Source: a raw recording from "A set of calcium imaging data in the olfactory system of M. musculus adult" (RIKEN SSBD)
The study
Two-photon calcium imaging in living adult mice, from sensory neurons to mitral/tufted (M/T) cells of the olfactory bulb, comparing activity during nasal airflow and during odors at several dilutions.

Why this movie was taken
It is one trial of a concentration series that also includes octylamine dilutions and a no-odor blank. The odor label 'Pna100' is read as probably phenethylamine, 1:100. The mouse is tracheotomized and sniffing is artificial, one cycle per 0.6 s (inferred). GCaMP3 (brighter when calcium rises) reports M/T cells, probably their dendrites in glomeruli (inferred). Both panels show the same 509 x 24 µm strip, 0.66 µm per pixel. Top, gray: fluorescence. Bottom: dF/F against the mean of 37-42 s; black no change, red +30%, yellow +80%, white +150% or more, blue -25%, cyan -50%. There are 377 frames, 0.106 s apart, each the mean of 3 scans, covering 37.0-76.9 s of a 77 s recording. Odor times are unknown, and may not match the baseline window. The dF/F is blurred (4 µm); detector offset, motion and bleaching are not corrected.

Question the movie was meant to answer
Does M/T-cell calcium change along the strip during this trial, and if so where, when and in which direction?

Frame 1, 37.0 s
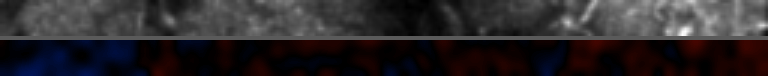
The tissue is the input layer of the olfactory bulb in a living mouse. Sensory axons carrying the same odorant receptor converge on a glomerulus and release glutamate onto the apical tufts of mitral and tufted cells, while local interneurons, many of them inhibitory, shape the output. Receptor activation and firing let calcium into M/T dendrites, and GCaMP3 reports it with a lag of tenths of a second, so decreases show only where there is resting activity to lose. In other studies airflow alone can drive sensory neurons mechanically, so artificial sniffing may already pace these cells; the trial asks what an odor, probably phenethylamine, adds or suppresses.

GCaMP3 fills a first mottled patch about 80-90 µm long, a second about 130 µm long, and brighter neuropil at the far end. Mouse glomeruli have a median effective diameter of about 78 µm (PMC12686850), so the first patch fits one glomerulus and the second is long enough for two. The dark gaps are probably vessels or periglomerular cells and weakly labelled tissue. The cells appear near rest: the first patch sits about 4% below its 37-42 s mean and the far neuropil about 3% above. This could be different sniff phases, slow spontaneous drift or noise, and one frame cannot separate them or show whether odor is present.

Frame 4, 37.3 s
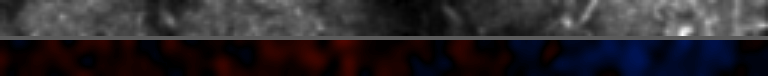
The M/T tufts are still near rest, but their small calcium-signal deviations do not share one time course. Within 0.3 s the first glomerulus-sized patch goes from slightly below its mean to slightly above, the second dips and then recovers to slightly above, and the bright far neuropil slips from just above to just below. Each deviation is only about 10% or less, and the fluorescence pattern itself is unchanged.

Because the signs reverse so fast, the slow drift suggested earlier is a less likely explanation. Tufts in one glomerulus share sensory input, so patch-wide swings could be weak airflow-driven activity peaking at different sniff phases; 0.3 s is half the inferred cycle. But GCaMP3 usually decays over several tenths of a second, and slight tissue pulsation or detector noise could produce swings this small. Only repetition every 0.6 s would support sniff pacing. Nothing here stands out as an odor response.

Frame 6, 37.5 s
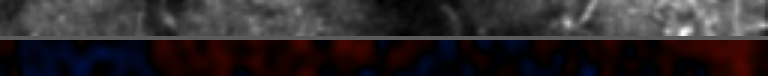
The M/T tufts are still near rest, and the two ends of the strip have swapped sign again. The first glomerulus-sized patch slides from about 3% above its mean to 2% below over 0.3 s, while the far neuropil climbs from 4% below to 3% above, most clearly at its outer edge. The second patch stays slightly above throughout, so it does not follow either end.

This nearly restores the pattern at 37.0 s, which is compatible with 0.6 s sniff pacing, but one return is not a rhythm. The first patch's fall is slow enough for GCaMP3 to follow: in beating heart cells its signal decayed in about 0.2 s (PMC4630588). Calcium clearing between puffs of airflow is therefore a reasonable reading. Breathing through the tracheotomy or the heartbeat could also tilt the bulb slightly and shift focus oppositely at the two ends, and noise adds to this. No sustained odor excitation or suppression is evident.

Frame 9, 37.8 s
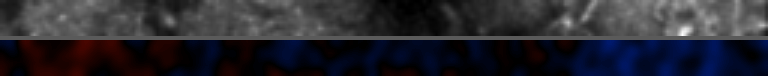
The M/T tufts remain near rest, but their weak alternation has now repeated: the first glomerulus-sized patch moves from below its mean, through a mixed state, to about 4% above, while the far neuropil sinks from about 3% above to 5% below over about 0.3 s. The second patch also falls, reaching its low slightly before the far neuropil and then partly recovering, much as it dipped around 37.1-37.2 s.

The first patch's highs come 0.6 s apart, at about 37.2 and 37.8 s, and the far neuropil's lows recur at nearly the same interval. This strengthens the case for a rhythm at the inferred 0.6 s sniff cycle. The far neuropil's graded decline is slow enough for GCaMP3 to follow, so tufts driven by airflow at different sniff phases are plausible. Breathing through the tracheotomy can have a similar period, however, and small focus changes remain possible although the structures show no obvious shift. With changes of only a few percent that keep reversing, the far neuropil's decrease is not evidence of odor suppression.

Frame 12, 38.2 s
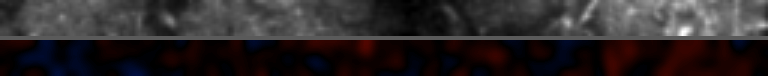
The M/T tufts are still near rest, and each group of tufts swings with its own timing. The first glomerulus-sized patch, above its mean at first, fades to slightly below. The second patch rises and peaks at about 7% around 38.0-38.1 s, then falls back toward its mean, while the far neuropil climbs from about 5% below to 3% above over 0.3 s.

The low-first, high-far arrangement has now appeared near 37.0, 37.5 and 38.2 s, averaging close to the inferred 0.6 s sniff cycle. Glomeruli driven by airflow at different phases would produce such a sequence. The second patch's largest gain is a brief band near its border with the dark gap, where a small pulsation could raise dF/F without calcium. Yet the tissue holds its place to within about 0.2 µm, and the dim tissue between the dark gap and the far neuropil swings only about a sixth as much as the second patch. A mechanical cause is therefore the weaker reading, though a small focus change is not excluded. Nothing persists long enough to suggest an odor response.

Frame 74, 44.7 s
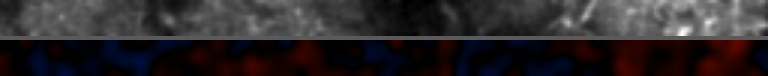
The M/T tufts keep a steady rhythm through 44.7 s without a lasting calcium change. The swing repeats every 0.60 s, the inferred sniff cycle: about 6% from trough to peak in the first patch, 12% in the second patch's half nearest the dark gap and 9% in the far neuropil. Average fluorescence and anatomy are unchanged, so neither sustained odor excitation nor suppression is evident.

The timing is fixed for each territory. The first patch peaks about 0.1 s before the second, and the far neuropil about 0.14 s after it. Timing is nearly uniform across the first patch and the second patch's gap-side half and steps at their borders, while the dim tissue between the dark gap and the far neuropil barely swings. The second patch's gap-side half even peaks slightly ahead of its other half, so the order is not a smooth sweep along the strip. This pattern fits glomeruli driven by airflow at their own sniff phases better than a mechanical pulsation. A no-odor trial of the same strip shows the same period and order, so odor is not needed. In other work the respiratory rhythm of the bulb is attributed mainly to the pressure sensitivity of sensory neurons (PMC8007577).

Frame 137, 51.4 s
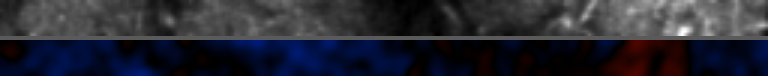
The M/T tufts now sit slightly below their 37-42 s mean, while airflow-paced activity continues on top. Averaged over the sniff cycle, the loss is about 4% in the second patch's half nearest the dark gap and about 2% in the first patch and far neuropil. The swing keeps its 0.60 s period and its order, first patch, then second, then far neuropil. The second patch dips as low as 9% below its mean, and the far neuropil ranges from about 9% below to 2% above.

Inhibition by local interneurons could lower resting calcium, but an odor cause is unlikely here: over the same seconds a no-odor trial of this strip sags as much or more, about 6-7% in the second patch's gap-side half and 5% in the far neuropil. The dim, non-rhythmic tissue loses only about 1%. Resting activity driven by airflow may be weakening slowly, as adapting sensory neurons would allow; bleaching or slight focus drift could contribute. No glomerulus shows sustained excitation.

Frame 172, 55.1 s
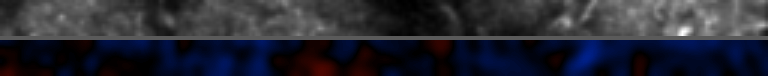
The far M/T neuropil has lost most of its positive phase, so its weak swing now runs from about 8% below its mean back to roughly zero. It is lowest near 54.1 and again at 54.6-54.7 s, so the 0.60 s rhythm persists. The first glomerulus-sized patch averages about 2% below its mean, while the second patch's half nearest the dark gap alternates between 9% low and slightly high, ending with a brief gain near its border with the gap.

The loss is uneven: largest along the bright process at the neuropil's inner border, about 6%, about 4% in the rhythmic far tufts and the second patch's gap-side half, and only 1-2% in tissue that barely swings. A no-odor trial loses calcium signal in the same places, by slightly more, so odor-evoked inhibition is not needed. Slow adaptation of airflow-driven input would weaken the most rhythmic territories most. The tissue has crept sideways by only about 0.2 µm, but bleaching and a small focus change remain possible, especially along the narrow process. No patch shows sustained excitation.

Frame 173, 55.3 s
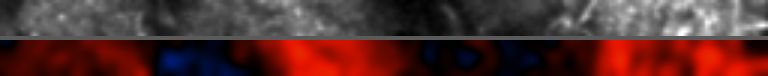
M/T tufts at several sites now brighten together, the first change to stand clearly above the resting swing and probably the onset of odor-evoked excitation. Within about 0.1 s, the far neuropil goes from about 4% below its mean to 22% above it, and the half of the second patch nearest the dark gap rises to about 26%. The first patch gains less, roughly 10%.

The dark gap and the near part of the second patch stay within a few percent of baseline, so a detector-wide jump is unlikely. The same fine structures brighten without visibly moving, which favors calcium entry over sideways motion. A no-odor trial shows no such rise, whereas three octylamine trials excite the second patch's gap-side half within about 0.6 s of this moment. The timing therefore probably marks odor arrival; the far neuropil's fast rise appears in none of those octylamine trials and may be selective for this odor. Sensory axons releasing glutamate onto selected tufts could produce this fast, uneven rise. The split response suggests that what I called the second patch may contain two glomeruli.

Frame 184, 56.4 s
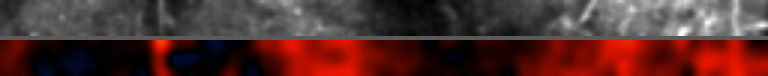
The M/T tufts go through a strong calcium transient that peaks near 55.5 s and then decays unevenly. The far neuropil averages about 70% above its mean at the peak, sags to 46%, rebounds to 55% near 56.0 s and falls to about 20% by 56.4 s. A fast rise with a graded, twice-peaked fall suits GCaMP3 and makes focus drift unlikely as the main cause. The second patch's outer half peaks near 46%, dips to 22%, rebounds to 41% at the same moment and ends around 23%. Two territories rebounding together about one 0.6 s cycle after the first peak points to a second sniff carrying odor.

The first patch peaks at only 12% and returns to about baseline within 0.8 s, and the second patch's inner part barely changes, so excitation is selective. A thin process between these patches brightens by 55.5 s and keeps gaining to 56.4 s, perhaps an M/T dendrite with more prolonged input. A no-odor trial has no such transient, so odor-evoked input is the likeliest cause; sensory adaptation or local inhibition may already be limiting the far neuropil's second response.

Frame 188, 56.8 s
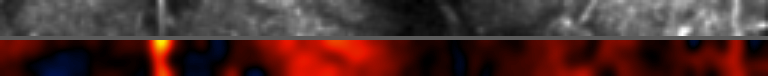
The probable odor-evoked response continues but is diverging between M/T tufts. The second patch's outer half brightens again, from about 23% to 45% above its mean at 56.5-56.6 s, then slips back to roughly 26%. Following peaks near 55.5 and 56.0 s, this third one fits renewed sensory input on each 0.6 s sniff. The rebound is about twice this territory's resting swing of 11%, as odor added to airflow-driven calcium entry would predict.

The far neuropil holds near 20% until 56.6 s, then falls to about 9% without a comparable rebound. Its sensory input may adapt faster, or local inhibition may be stronger. In another imaging study of M/T dendrites, glutamate input itself often adapted from sniff to sniff, so no added inhibition is required (PMC8059884). The thin process between the first two patches instead climbs to about 45% on average and 80% at its brightest end, with no clear sniff-by-sniff trough. It stays in place, so an M/T dendrite accumulating calcium is plausible, but so narrow a structure is sensitive to focus. The first patch stays within about 4% of baseline.

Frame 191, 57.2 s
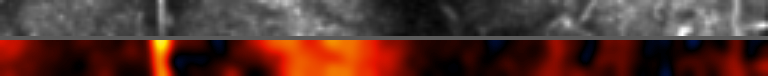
The M/T tufts in the second patch's outer half take another pulse of probable odor-evoked input. Their calcium signal sags to about 18% above the mean at 57.0 s, then climbs to 43% by 57.2 s, about 0.6 s after the last peak. This fourth rise strengthens sniff pacing, and it nearly matches the previous ones at 41-46%, so this glomerulus shows no clear adaptation over its first four sniffs. The swing of about 25% is more than twice its resting swing, and the preceding fall over 0.3 s is slow enough for calcium clearance reported by GCaMP3.

The far neuropil instead returns to about baseline, with parts slightly below it at 57.1 s, and barely recovers. It has essentially lost its sustained response, consistent with sensory adaptation or local inhibition. The thin process keeps climbing through the trough, to about 60% on average and above 80% at its brightest end, as expected if its calcium clears slowly. The first patch reaches about 6%, slightly above its resting peaks, so a weak odor contribution there is possible.

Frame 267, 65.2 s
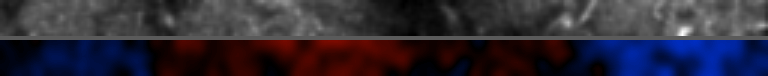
The M/T tufts have passed from sustained, sniff-paced excitation into a weaker mixed state. The second patch's outer half kept pulsing every 0.60 s, peaking at 42-48%, until about 62.1 s. Its peaks then dropped within a sniff or two to 20-27% and its troughs to about 4% by 64.2 s. Octylamine trials also weaken here at about 62 s, so odor delivery probably ended then, about 7 s after onset; remaining odor could sustain the later pulses. The thin process had already fallen from 70% near 58.3 s to about 4% by 60.8 s, consistent with calcium clearing.

The far neuropil had adapted to near baseline, with small pulses peaking about 0.1 s earlier in the sniff, relative to the outer half, than at rest. It gave one rebound to 15% at 62.0 s, then sank to about 12% below its mean. A no-odor trial is also about 8% low here, so little of this decrease can be assigned to odor. Its airflow swing, however, has halved to about 5%, against 10% without odor, which local inhibition or adapted sensory neurons could explain. The first patch, about 5% low, matches the no-odor trial.

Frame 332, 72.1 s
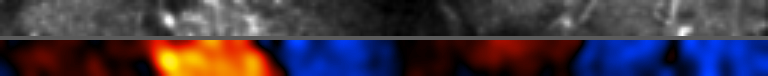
The M/T tufts lose their rhythm at about 70.1 s, probably because artificial airflow stops, and one neighbouring glomerular unit turns strongly active. The outer half of the second patch pulsed until about 69.8 s, fell from 14% above its mean to 14% below by 70.5 s, and settled about 17% low. The far neuropil dropped from about 10% to 16% low, and its swing vanished too. A no-odor trial shows the same stop and larger falls at the same moment. The decreases therefore fit loss of airflow-driven resting input better than inhibition by the active neighbour, although a focus shift when the flow stops could contribute.

The inner half of the second patch behaves oppositely: near 4% at 65.2 s, it creeps to 13% by 70.1 s, climbs to 36% at 71.0 s and reaches about 54% by 71.8-72.1 s. Without odor this half stays near or below baseline up to this time, whereas octylamine trials give it large, delayed rises, so prior odor probably matters. Lingering odor in still air, an offset response or release from inhibition could drive it. Each half is about 75 µm wide with a sharp border between them, so the second patch almost certainly holds two glomeruli. The first patch rises only to about 5%.

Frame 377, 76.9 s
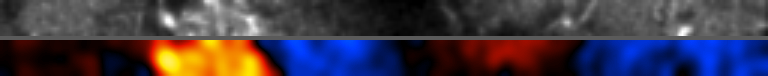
The M/T tufts end the trial without sniff pacing, probably in still nasal air, with one glomerulus strongly bright and its neighbours dim. The second patch's inner half keeps building, from about 54% to a peak near 74% at 74.4 s, then eases to 60%. GCaMP3 would normally fade within a second or so, so if this is calcium, entry must be continuing, perhaps from odor held in the nose, glutamate lingering among the tufts or a prolonged response after odor. Without odor the same half rises only to about 5-13% late, so most of this gain probably depends on the earlier odor.

The outer half and far neuropil stay about 15-20% low with no rhythm. A no-odor trial ends about 25% low in both, so this is probably lost airflow drive rather than odor-evoked inhibition. The first patch rises to 16% at 74.3 s and returns to about 2%, a change larger than its resting swing, and the dim tissue before the far neuropil reaches about 12-17%. Similar late recoveries occur without odor, so they may follow the end of airflow or a small focus change. The tissue moved sideways by only about 0.4 µm since baseline.

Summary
Sensory axons excite mitral/tufted (M/T) tufts within glomeruli, and local interneurons can suppress them. From 37 to 55 s the tufts followed the artificial sniff, with swings of 6-12% every 0.60 s, each territory at its own fixed phase, and a slight downward trend that a no-odor trial shares. At 55.2-55.3 s the far neuropil and the second patch's outer half brightened together. The far neuropil peaked near 70% and was back at baseline by about 57.1 s. The outer half pulsed with every sniff, peaking at 41-48%, until about 62.1 s, then more weakly to about 69.8 s. At about 70.1 s the rhythm stopped everywhere and the outer half and far neuropil fell below baseline, as they also do without odor. The inner half, creeping up since about 66-69 s, then climbed to 74% at 74.4 s and ended near 60%.

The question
Yes. Calcium probably changes selectively: up in the far neuropil for about 2 s and in the outer half for about 7 s from 55.2-55.3 s (compare 55.1 with 57.2 s), and up in the inner half from about 69-70 s. A thin process between the first two patches also rose, to about 70% near 58 s, and fell by 60.8 s. The first patch responded only briefly, with 12% at onset. A no-odor trial lacks the 55 s rise, and octylamine trials rise in the outer half within 0.6 s of the same time and weaken near 62 s, so odor probably ran from about 55 to 62 s. The decreases are not good evidence of odor suppression: the far neuropil is about 12% low at 65.2 s against 8% without odor, and the losses after 70.1 s are larger without odor. One trial per condition, with motion and bleaching uncorrected, limits how much can be assigned to phenethylamine itself.

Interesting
First, the resting rhythm is probably airflow-driven. Its phase is nearly flat within the first patch and the outer half, steps at their borders and is the same without odor, and it ends at about 70.1 s in both trials. Breathing, heartbeat or a sweep of focus explain this poorly. The fall when it stops suggests that airflow maintains part of the resting calcium. Confidence is fairly high for the rhythm and moderate for the fall, because a focus shift at flow offset could contribute; flow records and a calcium-insensitive red label would test it.

Second, the inner half became strongly active after odor and ended bright beside a dim outer half. Without odor it rose only about 5-13%, late; octylamine trials gave larger rises, in two of them already by 65 s. Odor held in still air, an offset response or release from inhibition could explain it. Confidence is moderate that odor matters and low for the mechanism; restarting clean airflow after odor, or blocking inhibitory receptors, would help.

Third, the two early responders had different time courses. The far neuropil adapted within about 2 s, its remaining pulses came about 0.1 s earlier in the sniff relative to the outer half, and its airflow swing later halved. The outer half pulsed at nearly constant height for 7 s. Receptor adaptation or glomerulus-specific inhibition could explain this; in other work adapting and suppressive M/T responses mostly mirror the glutamate input itself (PMC8059884). Confidence is high for the difference and low for its cause; imaging sensory axons and M/T tufts together across dilutions would separate them.

